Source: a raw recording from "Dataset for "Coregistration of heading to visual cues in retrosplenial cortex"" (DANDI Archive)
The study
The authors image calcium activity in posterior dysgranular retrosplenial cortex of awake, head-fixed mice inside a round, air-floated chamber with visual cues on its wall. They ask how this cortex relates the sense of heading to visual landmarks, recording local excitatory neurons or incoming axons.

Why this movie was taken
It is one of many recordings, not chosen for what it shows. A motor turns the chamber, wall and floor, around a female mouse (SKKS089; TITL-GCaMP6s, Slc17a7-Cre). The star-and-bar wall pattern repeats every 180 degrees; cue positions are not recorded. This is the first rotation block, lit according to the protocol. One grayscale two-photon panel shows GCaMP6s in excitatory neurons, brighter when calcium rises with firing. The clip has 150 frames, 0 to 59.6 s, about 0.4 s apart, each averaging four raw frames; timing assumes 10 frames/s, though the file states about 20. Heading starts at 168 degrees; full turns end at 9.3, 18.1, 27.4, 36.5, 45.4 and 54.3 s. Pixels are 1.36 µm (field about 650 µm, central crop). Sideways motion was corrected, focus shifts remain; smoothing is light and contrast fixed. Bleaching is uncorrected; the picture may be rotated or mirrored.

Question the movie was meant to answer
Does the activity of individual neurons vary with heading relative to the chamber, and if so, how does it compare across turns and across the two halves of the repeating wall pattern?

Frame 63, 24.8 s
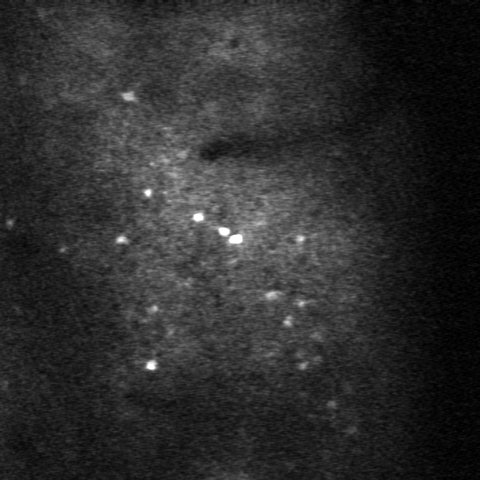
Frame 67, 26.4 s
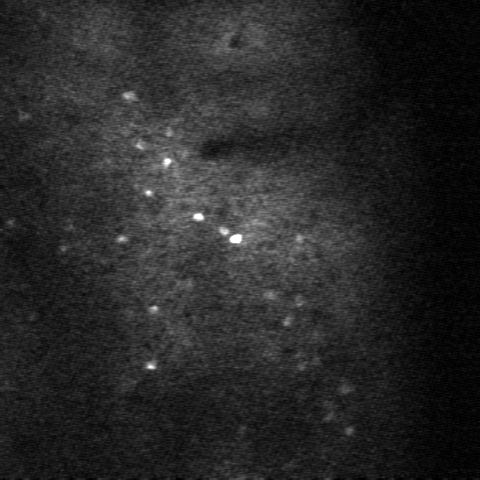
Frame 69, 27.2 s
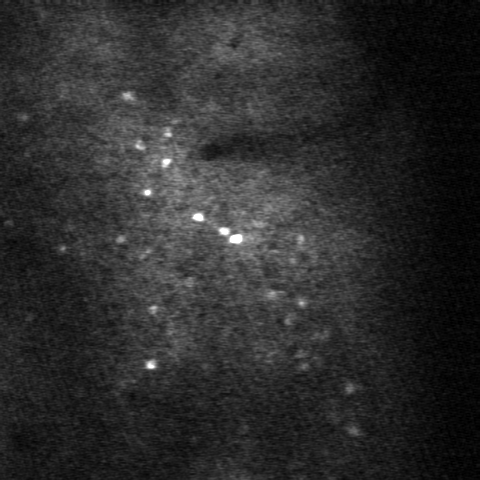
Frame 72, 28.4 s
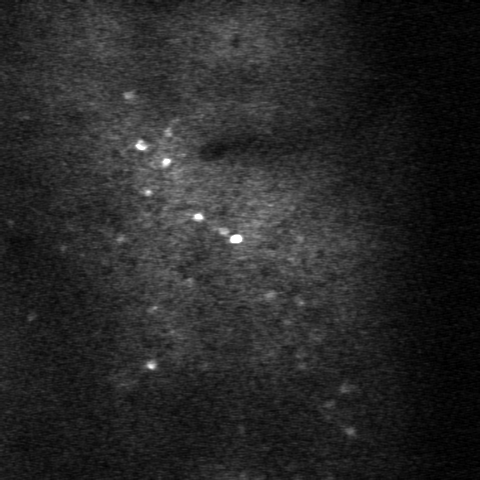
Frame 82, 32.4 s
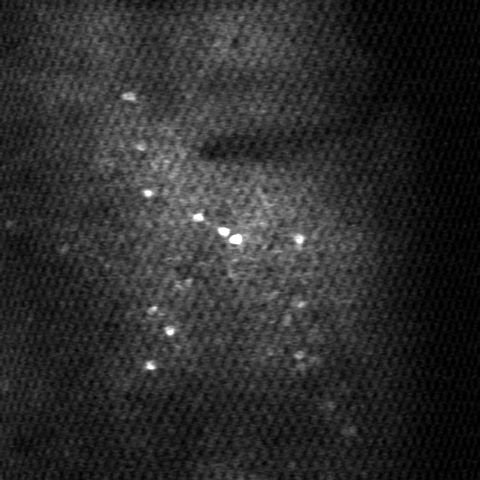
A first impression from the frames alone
One neuron repeatedly switches on just past the half-turn and not in the opposite half. Seen: this cell turns on near 185, 190 and 185 degrees into turns four, five and seven, and near 235 degrees in turn three. It has no second peak half a turn away. A cell driven only by a wall pattern that repeats every 180 degrees should fire twice per turn, so a one-sided response would need another cue or an internal heading estimate (established logic). Against this, it has no bout in turns one, two or six, and each onset falls within a frame or so of a rise in the background. Rotation-locked tissue movement or arousal could therefore produce the pattern.

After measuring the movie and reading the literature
One-sided neuron follows whole-field bursts
One mouse cortical neuron switched on strongly past the half-turn point in four of seven chamber turns and not half a turn later, but the largest bursts of the whole field came at the same moments and account for its apparent heading preference, so this minute of recording cannot show that the cell itself signals heading.

The tests that would decide this came out against a heading reading or could not be run. No darkness block, pupil, running or second recording of this cell was available, and removing whole-field activity with a flexible model removes the heading preference (p = 0.95).

What is seen is sound. A neuron beside a permanently clipped cell is a distinct blob. It is nearly silent for two and a half turns, then switches on strongly at 236, 184, 191 and 184 degrees into turns three, four, five and seven: 4 of 7 turns. No comparable rise begins in the opposite half. Smaller rises do occur elsewhere (336-352, 152, 145 and 105 degrees), and the clipped plateau in turn five could hide more.

With one event rule it is the most one-peaked of 46 cells, familywise p = 0.022. That is fragile: eight other rules give 0.08 to 0.62, plain vector length gives 0.12, and trial reliability 0.015 before correction, with about the number of such cells that chance predicts.

Whole-field bursts explain more. All four onsets lie within a frame of strong bursts, and this cell follows whole-field rises more closely than any other detected cell (r = 0.60). Among 13 bursts with room for the cell to rise, all 4 of the largest brought rises above 900 units and 0 of 9 smaller ones brought a rise above 1,000. Smaller bursts at the preferred heading gave +12 and +450. Every one of the largest fell in the preferred range, so heading and burst size cannot be separated. Big bursts are themselves clustered there (9 of 11 frames, from few turns), which may be chance, arousal, a once-per-turn mechanical cue (the chamber slows at 300-360 degrees heading), or a shared heading or landmark signal. The cause is untested. If the burst itself carries heading, my correction is too strict.

Sideways motion and neuropil spill are unlikely; z was not measured directly. Averaging to 0.4 s cannot make the bouts but hides whether burst or cell leads. The one-minute excerpt is the main weakness.

None of five other movies has a surviving one-peaked cell, but they hold three turns each and miss most injected cells.

The source paper already used this wall to separate one-peaked heading cells from two-peaked landmark and alignment cells. At best this cell is one member of that class; locomotion modulation in this area is also known. Nothing established here is new.

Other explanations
1. Heading- or landmark-type neuron with burst-scaled gain (about 25%). For: one-sided rises in 4 of 7 turns; the published class exists. Against: no tuning left after flexible burst correction; turns 1, 2 and 6 have no large bout; familywise result depends on the event rule.

2. A once-per-turn mechanical, tactile or odour cue driving both the bursts and the cell (about 7%). For: the chamber is slowest at 300-360 deg heading (36.6 versus 43.7 deg/s at 60-120), just before three of the four onsets; big bursts cluster by heading. Against: whole-field brightness overall is not heading-locked (p 0.33), nor are all population onsets (p 0.60).

3. Focus or sideways movement (about 2%). Residual shifts are 0.3 px or less; similarity dips match interference-pattern frames; correlation with the cell -0.18. True z position was not measured.

4. Neuropil or spill from the clipped neighbour (about 1%). Neuropil changes about 200 units against about 2,000; blobs distinct.

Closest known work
Nearest, opened: PMC10082791. Same preparation and symmetric-wall test, one-peaked cells across many recordings and in darkness. Here there is one cell, lit, about 6.6 turns, with burst coupling. Nothing established is left as new.

PMC9761682 (opened, passages): rat RSC unidirectional and multidirectional cells in symmetric compartments; freely moving.

PMC7438634 (opened, passages): mouse RSC two-photon, locomotion modulates neurons strongly, visual-locomotion integration supralinear; no heading test.

PMC10932540, PMC6124005 (search abstracts only): RSC head-direction cells, ADN synchrony, opposing landmarks.

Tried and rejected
- My earlier reading that bursts alone do not explain the cell: withdrawn after size-matching the bursts.
- The familywise p of 0.022 as firm evidence: rejected, only one of nine event rules gives it. Synthetic random-phase bouts were also flagged 11 of 100 times at p < .05; one-sided ones 56 of 100.
- Field-wide excess of tuned cells: none convincing in main or five other movies.
- Matching same-mouse fields: different tissue.
- Focus, shift and pattern-noise explanations.
- Processing: single plane, no projection. Averaging four raw frames (0.4 s, about 16 deg) cannot create the bouts but blurs which of burst and cell rises first. Clipping hides peak shape and extra peaks. The excerpt (600 of 1,950 raw frames) gives too few turns and could itself have produced the apparent heading lock by chance.

